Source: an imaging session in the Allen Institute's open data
# At rest, upper-layer visual cortex faintly echoes the picture it has just seen

About half an hour into a visual task, a mouse stopped running. Twelve minutes later it stopped working. The same pictures kept flashing, and the excitatory cells of its primary visual cortex stayed about as active as before. What changed was when they fired. While the mouse ran, the circuit answered each picture once. At rest it often answered twice: it responded, fell quiet, and then burst again about 350 ms after the picture had vanished, with only a grey screen in view. Some of the cells that had just signalled the picture fired again in this second burst.

All measurements here come from one patch of cortex in one mouse on one day. Work by others is named as such, and the mechanisms are proposals.

## The circuit and the experiment

The 490 cells lay 175 µm deep, in layer 2/3. Excitatory cells in this layer receive visual signals from layer 4 and the thalamus, excite one another, and send the result to other cortical areas. Local inhibitory cells keep their firing sparse, and arousal alters both their input and their inhibition.

The cells carried the slow calcium indicator GCaMP6s and were imaged 31 times a second. An "event" below is a sharp rise of calcium in one cell body, beyond any rise in the surrounding tissue. It probably marks a short cluster of spikes, and many single spikes will have been missed. The surrounding mesh of axons and dendrites, the neuropil, gives a second signal that pools the activity of many excitatory cells.

The mouse, a 16-week-old female, was head-fixed on a running disc and had seen the same eight natural pictures in 21 earlier sessions. One picture was flashed for 250 ms every 750 ms, and the mouse earned water by licking when it changed. A few presentations, 172 in all, were left out. Five minutes of grey screen preceded and followed the hour-long task, and a short film was shown at the end.

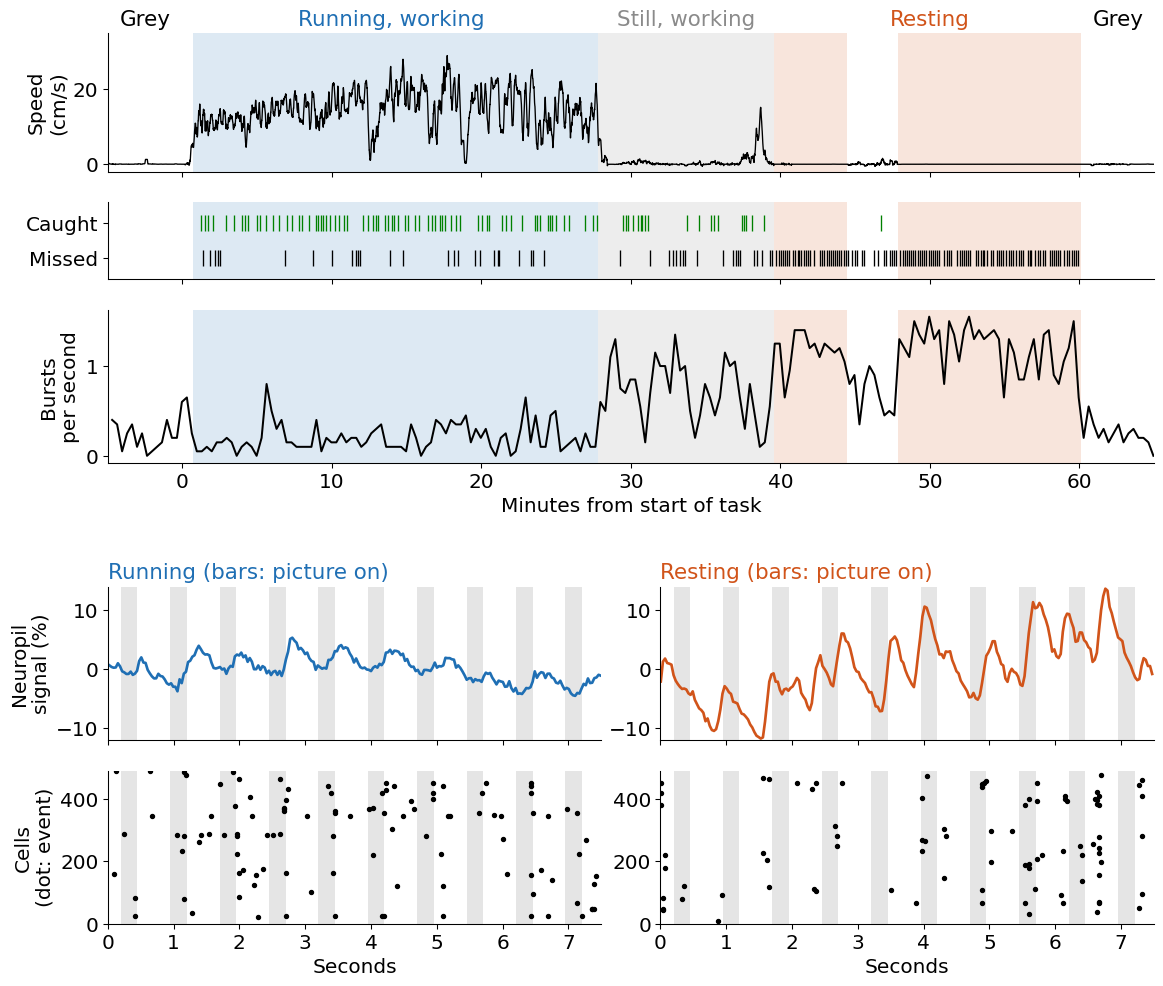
The mouse divided the hour into three parts. For 27 minutes it ran, averaging 15 cm/s, and caught 72 of 98 changes. It licked on 3 of 15 trials with no change, and cut many other trials short by licking early. For 12 minutes it was mostly still and caught 19 of 38. It then rested, with a pupil about a fifth narrower, and caught none of 101. Rest lasted 17 minutes, not counting one spell of fidgeting and licking, left unshaded in the figure. The lower panels show a few seconds of running and of rest.

## A familiar picture visibly drives only a handful of cells

Every cell was active at some point in the task, but the median cell produced only 0.8 events a minute. The busiest tenth supplied 40% of all events. A single presentation was accompanied by events in 4.6 cells on average during running and 4.5 at rest, about 1% of the population. Even that count includes background firing: when the picture was left out, about two cells were active in the same interval during running, and three at rest.

Nearly half the cells, 221, favoured some pictures over others more than chance allows in at least one state, but most did so only occasionally. A core of 42 cells was selective and answered its best picture on more than 8% of presentations. These are called the picture cells below. Four in five of them had no second picture that was even half as effective. The typical one responded on about a fifth of presentations, and the best on 96% during running.

So few cells were enough to tell the pictures apart. Events from one held-out presentation identified the picture 82% of the time during running, against 12.5% by chance. The 42 picture cells alone gave 80%, and the other 448 together gave 43%.

Each picture cell kept its own timing. Typical delays ranged from about 100 to 350 ms after picture onset, and the six latest cells fired after the picture had gone off. Their order was largely the same in running and rest (rank correlation 0.74 among 24 cells active in both). Cells that preferred the same picture also fluctuated together from trial to trial, weakly but more than other pairs (correlation about 0.03 against 0.01 or less during running). They lay hardly any closer together.

Cells without a favourite picture were not necessarily blind. The film drove repeatable responses in 36% of them, and in 33% of those with a preference. Sparseness probably reflects narrow tuning and a high threshold, with eight pictures sampling little of what the cells can respond to. Familiarity may add to it: Garrett and colleagues (2020) found fewer and more selective responses to trained pictures than to new ones in this task.

## Rest gathers the firing into brief bursts

The mean event rate barely changed with state, from 1.2 per cell per minute during running to 1.4 at rest. But the resting circuit delivered its activity in bursts, seen as abrupt brightenings of the neuropil across the whole field. Bursts came 0.2 times a second during running, 0.7 times while the mouse was still but working, and 1.2 times at rest. The switch took less than a minute once running ended.

A typical resting burst raised the neuropil signal by 6% in little more than a tenth of a second. It drew events from only five cells, usually between two and twelve. Yet bursts held 64% of all resting events in 23% of the time. The same moments in other picture cycles held 26%, so the cells were following the bursts as well as the stimulus.

Cells entered bursts in a loose order. A cell that was early in half of the bursts tended to be early in the rest (correlation about 0.5, allowing for the order in which the microscope scanned them). These preferences had a spread of only about 12 ms, against 38 ms of scatter from burst to burst, and differences in the speed of calcium signals could contribute to them.

Stillness alone did not produce frequent bursts. On the opening grey screen, when the mouse was still and its pupil was at its smallest, they came only 0.2 times a second. When the pictures ended, the rate fell from 1.1 to 0.4 a second between the 40 seconds before and after, although the mouse neither ran nor licked. Rest appears to make the circuit prone to bursts, and the pictures set them off.

Brain movement is an unlikely cause, because the tissue moved far less at rest. Nor were the bursts locked to a steady 2 Hz flicker, presumably instrumental, that was removed from the signal. Some related mouse lines have epileptiform discharges (Steinmetz and colleagues, 2017). The small size of these bursts and their dependence on pictures argue against that, though no electrical recording was made.

## Each picture leaves a lull, and at rest a rebound

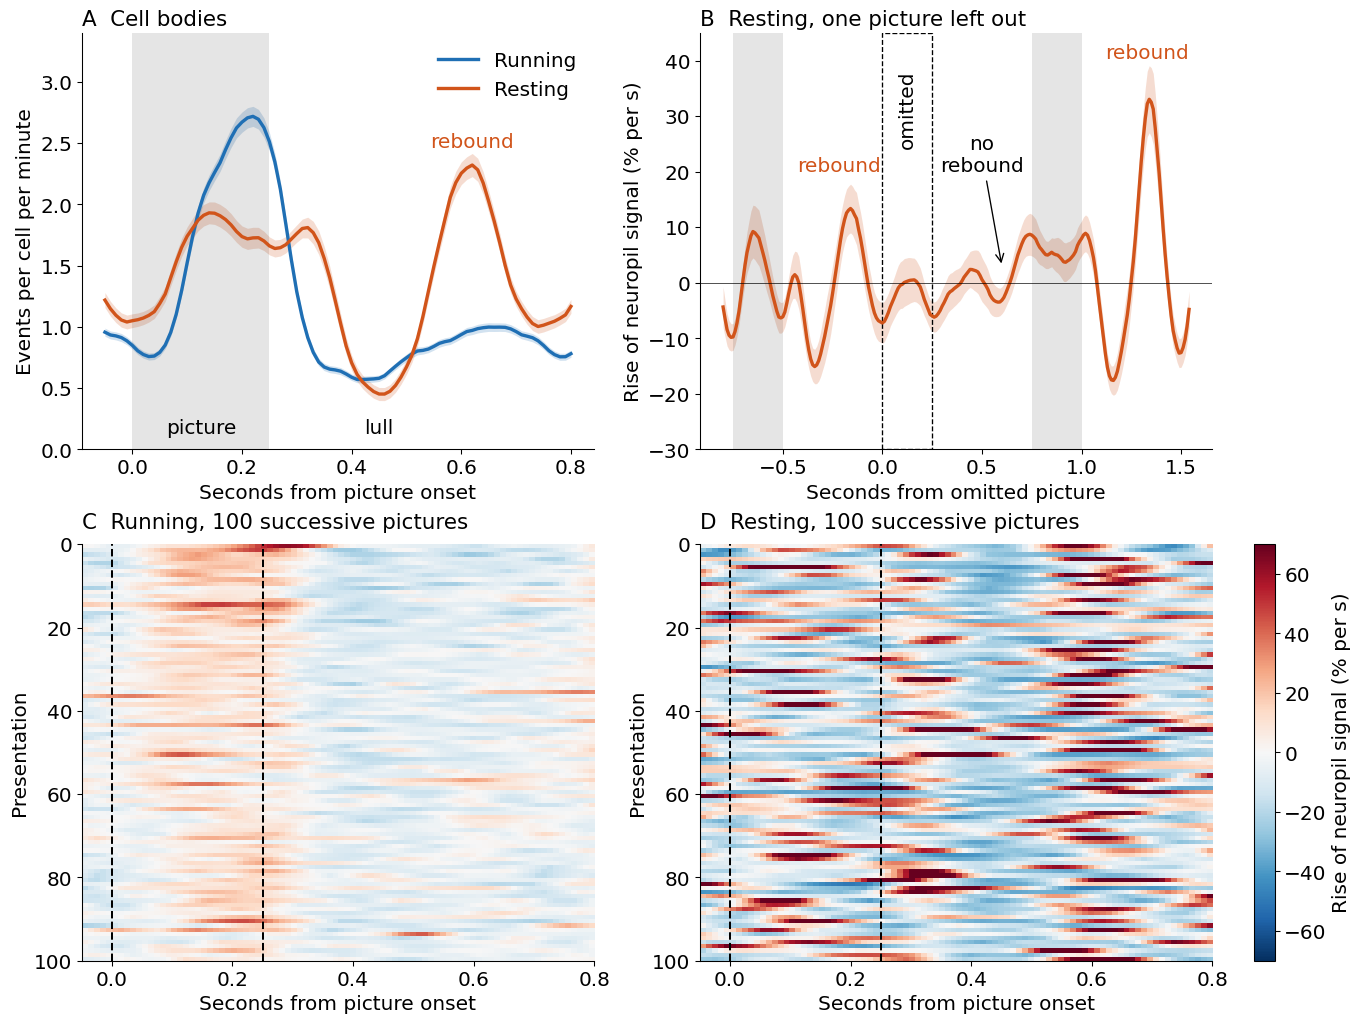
In both states, activity dropped about 200 ms after the picture disappeared, to 0.5–0.6 events per cell per minute. That is roughly half the rate at the same moment when no picture had been shown, so the picture leaves suppression behind it.

The running circuit recovered gently from this lull. The resting circuit overshot. Its rate rose fourfold and peaked about 600 ms after picture onset, at a level as high as the response to the picture itself (panel A). A burst fell at this moment after 37% of pictures at rest, 19% while the mouse was still but working, and under 1% during running. Panels C and D show the contrast on single presentations. The timing hardly depended on what had been shown: for all eight pictures, the neuropil rose fastest between 585 and 610 ms. Every picture lasted equally long, so either its arrival or its disappearance could have set this delay.

Because the rebound comes just before the next picture, it could be mistaken for anticipation. The omitted pictures argue against this (panel B). A burst followed only 3 of 48 omissions at rest, although the next picture was just as due. After that next picture the rebound returned, with about twice the usual rate of cell events.

The rebound tracked behavioural state more closely than elapsed time. It followed 6 of the first 24 pictures of the task, before the mouse had begun to run. It vanished again when the mouse briefly resumed running near the 38th minute, following none of 49 pictures. Short pauses within the running period, when the pupil stayed wide, did not bring it on (1–2% of pictures), so it seems to need low arousal as well as stillness.

Other work offers a possible mechanism. Visual stimuli can set off 3–5 Hz swings of membrane potential in mouse visual cortex (Einstein and colleagues, 2017), and this rhythm has been tied to the loop between thalamus and cortex (Nestvogel and McCormick, 2022). Thalamic relay cells, when hyperpolarised, fire a burst on release from inhibition. A picture could trigger inhibition in either state, with only the resting thalamus rebounding from it. The lull and rebound together last about one cycle of that rhythm, but there was no sustained oscillation here: the gaps between bursts largely followed from the timing of the pictures. The thalamus was not recorded, and a cortical origin remains possible.

## The rebound carries an echo of the picture

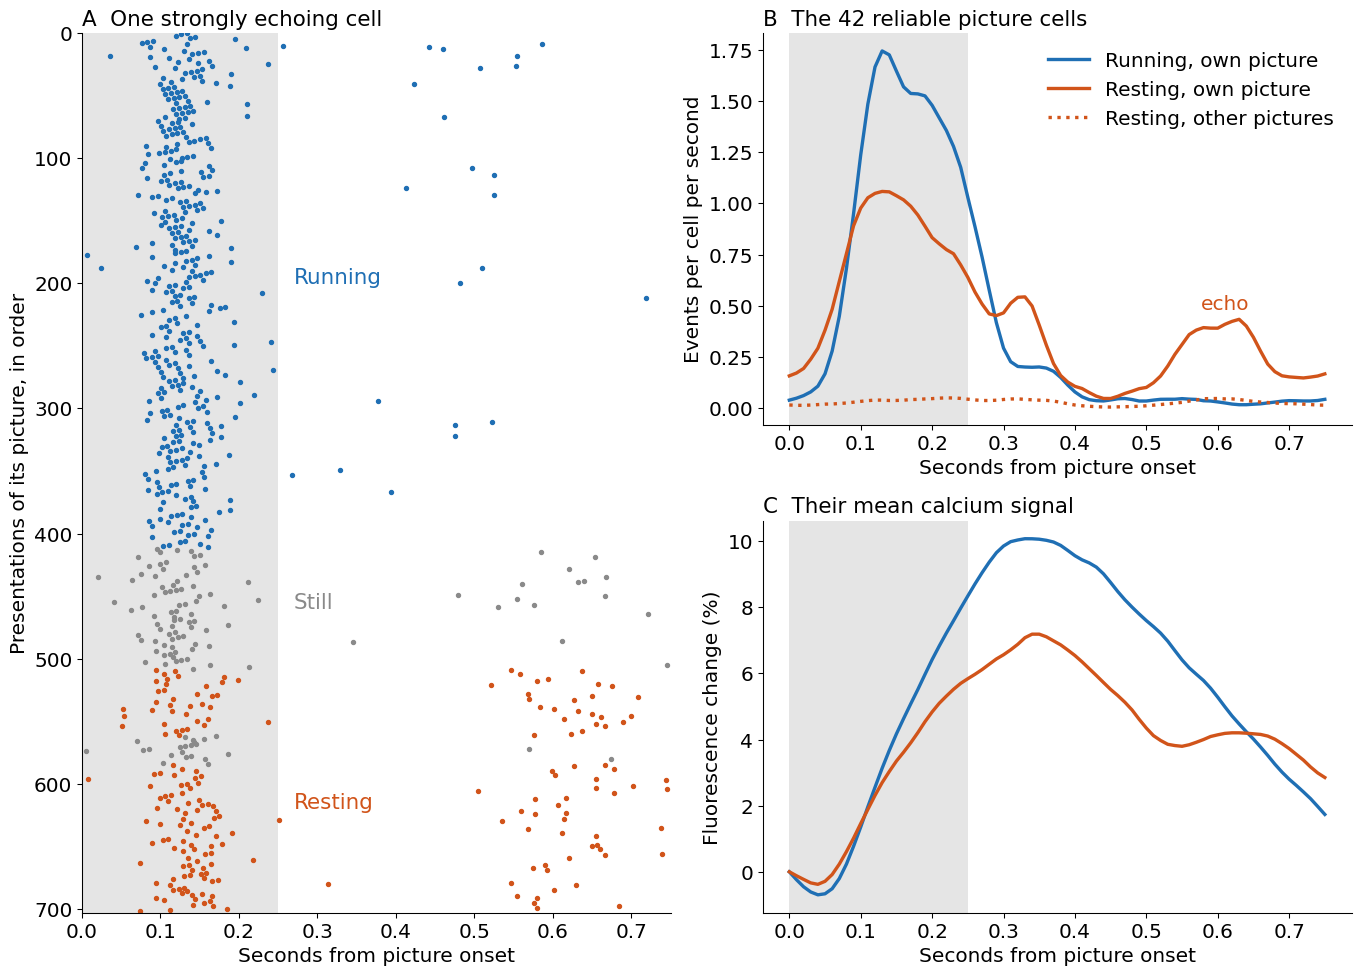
At rest, a picture cell fired during the rebound on 5.9% of presentations of its own picture, against 0.6% after other pictures (panel B). During running it fired at that moment on only 0.6% of presentations of its own picture, even though its first response was stronger. The cell in panel A, one of the strongest examples, shows the change plainly: a second column of events appears once the mouse stops. The gap between states narrows if weaker rises on the tail of the first response are counted as events. But the echo is also visible in the mean calcium signal, which decays steadily during running and turns upward again at rest (panel C).

The echo was uneven. Ten of the 42 cells echoed on more than a tenth of presentations, and five supplied about half of the effect. Cells that answered the picture early echoed most. The twelve with delays under 170 ms did so on 12% of presentations, the 24 intermediate cells on 4.5%, and the six latest on 0.6%. But the early cells also answered the picture itself about twice as often as the others, and this reliability predicted a cell's echo better than its delay did.

Across the population, the picture-specific pattern in the rebound resembled that of the first response, with a correlation of 0.57 after allowing for noise. During running the corresponding figure was 0.06, again counting only sharp rises. A readout trained on first responses named the picture from the late activity 31% of the time at rest and 16% during running. The running circuit did keep some trace of the picture, since a readout trained on the late activity itself reached 32%, close to the 36% at rest. What rest added was the reuse of the same cells.

There are reasons not to call this replay. The picture's own cells supplied only about 14% of rebound events. Also, a cell that still holds calcium may show its next spike more clearly, which would exaggerate an echo. On presentations where a cell had not responded, and with its calcium level matched, the advantage of its own picture shrank from ninefold to two- or threefold. Much of the echo may therefore be lingering excitability or visibility, but some specificity survives.

Funayama and colleagues (2015) described a late, orientation-selective reactivation of mouse visual cortex after very brief flashes. Theirs lasted around two seconds, whereas this one is brief and depends on state. A reasonable guess is that a largely unselective burst sweeps through the layer and tips over the cells that the picture has left closest to threshold.

## The set of responding cells partly changes

Similar totals in running and rest concealed a turnover. Eleven of the 42 picture cells lost more than half their response at rest, falling on average from 33% of presentations to 5%. That fall was complete within the first four minutes after running ended. Twelve others more than doubled theirs, from 2.5% to 21%. Changes this large affected 55% of picture cells between states, against 25–32% between two halves of one state.

Over all cells, picture preferences correlated at about 0.9 between halves of one state and 0.54 between states, after allowing for noise. The resting circuit still identified the picture from its events 76% of the time, while the mouse ignored every change. Graded calcium signals also lost little once their slow decay was allowed for, falling from 88% to 80%. A readout trained on events during running scored 61% at rest.

Arousal may shift the balance of inhibition differently for different cells, but the cause is not settled here. The tracked eye pointed slightly differently in the two states. When horizontal gaze during running matched that at rest, the eleven fading cells responded on only 18% of presentations, so gaze may explain about half of their loss. They recovered only partly during later moments of arousal, and slow drift of the tissue may also contribute.

## A change recruits extra cells, mainly during running

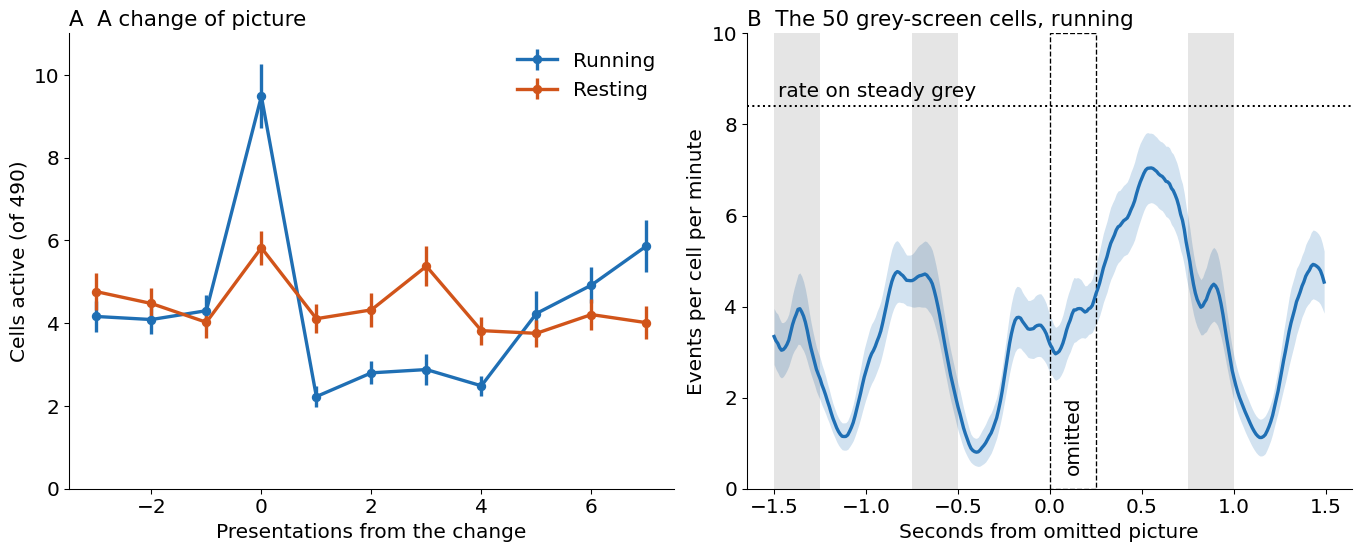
During running, a changed picture activated 9.5 cells, against 4.6 for a much-repeated one (panel A). The difference held at matched running speed. The picture's own cells contributed 2.4 instead of 1.5, but most of the extra cells came from outside the reliable core. At rest the change had much less effect, 5.8 cells against 4.3.

This patch also registered changes that the animal did not act on. During running, caught changes recruited 9.5 cells and missed changes 9.1. The earliest part of the response was somewhat larger for caught changes, but two pictures accounted for 17 of the 26 misses, and for a given picture the response did not reliably predict the mouse's choice. The outcome showed clearly later: for three seconds after a rewarded change, as the mouse slowed and drank, activity fell to 0.7 events per cell per minute, against 1.1 after a miss.

Adaptation is the simplest explanation for the change response. A new picture would arrive through synapses that have not just been used, and lift weakly driven cells over threshold. Consistent with this, an unchanged picture recruited 6.1 cells during running when a single omission had given the circuit time to recover.

## Omissions release cells that prefer a blank screen

A missing picture caused no population response at the moment it was due. Thirteen cells, under 3%, did fire more as the gap lengthened. They were also unusually active on the steady grey screen, where nothing was expected, with a median of 3.2 events a minute against 0.6 for other cells.

The 50 cells most active on grey show what probably happens (panel B). During running, each picture pushed them down to about one event a minute, and they had recovered to about four when the next arrived. An omission let them climb to 6.4. On steady grey, with the mouse still, their rate was 8.4, although cells picked in one grey period managed only about six in the other. At rest the climb during omissions was not reliable.

These cells need not be signalling a violated prediction, because release from picture-driven inhibition would produce the same pattern. Garrett and colleagues found a similar ramp in VIP interneurons, which can free excitatory cells from inhibition and might help here.

## What the session suggests

In this patch of cortex, average activity said little about the animal's state, while timing said a great deal. The running circuit fired most while the picture was present and marked changes strongly. The resting circuit still distinguished the pictures, but marked changes weakly and added a delayed burst containing a faint, partial copy of its response. Running, arousal and thirst probably all declined together, so their roles cannot be separated. Whether the echo serves memory, or is simply how an idle circuit recovers from a stimulus, remains open.

